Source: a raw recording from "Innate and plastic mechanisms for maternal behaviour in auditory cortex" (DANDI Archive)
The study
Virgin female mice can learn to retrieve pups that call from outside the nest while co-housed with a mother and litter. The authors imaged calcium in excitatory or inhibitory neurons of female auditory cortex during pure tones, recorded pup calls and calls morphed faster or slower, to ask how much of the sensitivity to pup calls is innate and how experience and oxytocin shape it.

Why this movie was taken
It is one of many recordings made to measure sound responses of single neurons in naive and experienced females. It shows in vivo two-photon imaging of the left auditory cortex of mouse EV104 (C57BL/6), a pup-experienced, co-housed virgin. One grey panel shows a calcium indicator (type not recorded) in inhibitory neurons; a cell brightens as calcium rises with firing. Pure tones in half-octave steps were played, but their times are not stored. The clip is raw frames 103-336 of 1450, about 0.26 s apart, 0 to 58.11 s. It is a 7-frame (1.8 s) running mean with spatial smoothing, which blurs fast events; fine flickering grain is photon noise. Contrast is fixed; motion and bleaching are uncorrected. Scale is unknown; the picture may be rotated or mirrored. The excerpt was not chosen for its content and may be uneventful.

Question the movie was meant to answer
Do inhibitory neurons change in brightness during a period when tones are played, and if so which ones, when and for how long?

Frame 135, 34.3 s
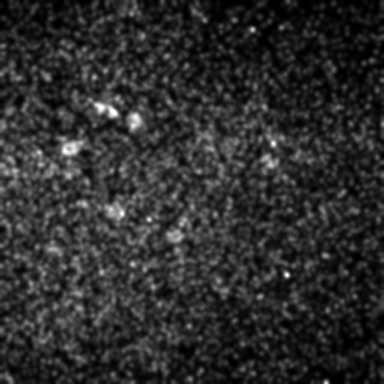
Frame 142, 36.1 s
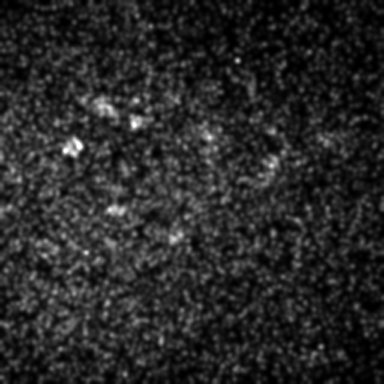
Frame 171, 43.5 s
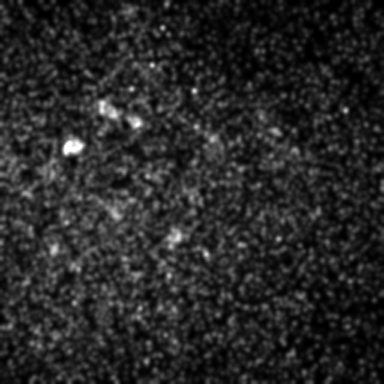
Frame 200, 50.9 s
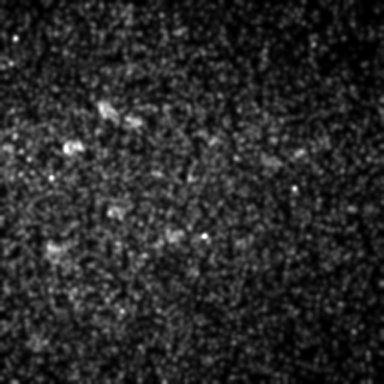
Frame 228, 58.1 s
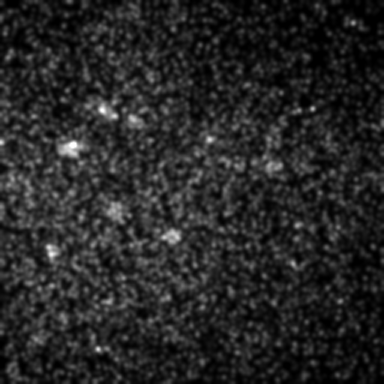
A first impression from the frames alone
One inhibitory soma makes a calcium event of several seconds, off the shared rhythm. Seen: the soma climbs from about 49 s, is high from 51.5 to 55 s and is weak again by 56.3 s, standing over three times further above its surroundings than at 20-30 s. Its neighbours do not follow. Inference: sustained or repeated spiking from state-dependent or recurrent drive, perhaps triggered near the small rise at 49.7 s but outlasting it. A local shift in depth is the main alternative.

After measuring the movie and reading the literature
One inhibitory cell brightens alone, once
One of nine measured inhibitory cells in a mouse's hearing cortex brightens for about five seconds while the other eight do not rise, a single event of a kind already known, whose cause cannot be tested in this clip.

Late in the clip one inhibitory soma brightens and the other eight measured cells do not. It stands 17 units above its surround at 20-30 s and 64 units at 51.5-55 s. It begins to climb at 48.6 s, reaches half height at 50.7 s and falls through half at 55.8 s. In a scan of 1,000 background discs the largest rise is 21 units, against 44 here. The cell's variance is 3.3 times the photon-noise prediction; the other eight give 0.54-1.80. Most neighbours therefore show little measurable activity, so 'off the shared rhythm' is a weak statement.

The processing is unlikely to have made the event. A seven-frame mean stretches a flash to 1.8 s, not 5 s. Non-overlapping averages show two high values in a row (66, 67), with 44 before and 28 after, and the disc median rises as well, so a few bright specks cannot explain it. The display cap clips about 10% of the disc's pixels in the event, which would understate it. The excerpt does matter: it ends with the cell rising again, and its 20-30 s baseline is unusually dim.

The cell is also raised at 0-7 s and 9-11 s, but those episodes are smaller in z (1.8, 1.9) and other cells are high then too. So the solitary event is one of one.

Movement is the main rival, at about 18%. Two of eight neighbours dip during the event (z about -3), and the overall cell pattern is in the lower quarter of its range (rank 6 of 27). Against this, six neighbours stay level, neuropil barely changes, and the same measure catches a plain focus loss in movie 480. It was not calibrated for small local shifts, and there is no structural channel.

The cause is untested. A 5.1 s background rhythm may reflect tones (inference); the soma is not locked to it (p=0.67), though a response to one frequency would be missed. Sustained spiking is inferred: the indicator and its decay are unknown.

Long events occur in four of five other movies. Largely solitary ones that pass the field-pattern check occur in two: one cell in 472 and one in the naive mouse 814. A third candidate, in 472, failed that check. Such events thus need neither tones nor pup experience, as far as these few cases show.

The source paper was not readable; its record mentions no such event. In visual cortex a somatostatin subgroup is active independently of its neighbours (PMC6557841), and auditory somatostatin cells vary in their relation to arousal (PMC10216262). What remains new is only the setting. The event is real and of a known kind.

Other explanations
1) Local depth or non-rigid shift, about 18%. For: slow drift of about 0.7 enlarged px, two cells dipping together, field pattern in the lower quarter. Against: six of the other eight cells stay within z -1.1 to +0.9, and the pattern stays within the clip's range. The same measure catches a plain focus or motion loss in 480 (r 0.98 to 0.61, gain 0.39). It is less sensitive in this noisy movie and was not calibrated for small local shifts.
2) Slow drift of the cell's baseline, about 4%: after removing a quadratic drift the event is still +31.6 against a residual SD of 9.6.
3) Neuropil, under 3%.
4) Photon noise, bright specks or averaging, under 1%: the disc median also rises, 20.7 to 72.8.
Driver, if the rise is neural: tone response, about 30%. The background has a 5.1 s rhythm that may be the tone interval (inference); folding the soma at 20 frames gives p=0.67, which would miss a response to one frequency only. Arousal or recurrent drive: untested.

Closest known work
Nearest: PMC6557841 (passages opened), two-photon calcium imaging of inhibitory types in mouse visual cortex. One somatostatin subgroup is spontaneously active but uncorrelated with its neighbours; parvalbumin and VIP cells are highly synchronised. Same: an inhibitory soma active without its visible neighbours. Differs: visual cortex, spontaneous activity, typed cells; here auditory cortex, untyped cells, tones playing, one event. Left as new: only the region and setting, with one event.
PMC10216262 (passages opened): somatostatin and other cells in mouse auditory cortex relate heterogeneously to arousal; pupil and running recorded, unlike here.
PMC4460767 (passages opened): VIP and PV spontaneous and tone-evoked spiking in auditory cortex under anaesthesia; passages read do not address seconds-long calcium events.
PMC6751373, PMC8058405 and PMC7459331: opening lines only; movement and VIP effects, and prolonged bursts to trained sounds.

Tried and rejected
Phase correlation for motion failed on a library argument; brute-force cross-correlation replaced it. Deconvolving the running mean left too much noise to tell a plateau from two bursts. Folding at 5.12 s: p=0.67 for this soma; (136,121) p=0.048, not significant across nine cells. My earlier claim of several solitary events in this soma was withdrawn after a check (299,181) was dropped as a repeat. The -0.32 correlation with (136,121) was not read as inhibition.

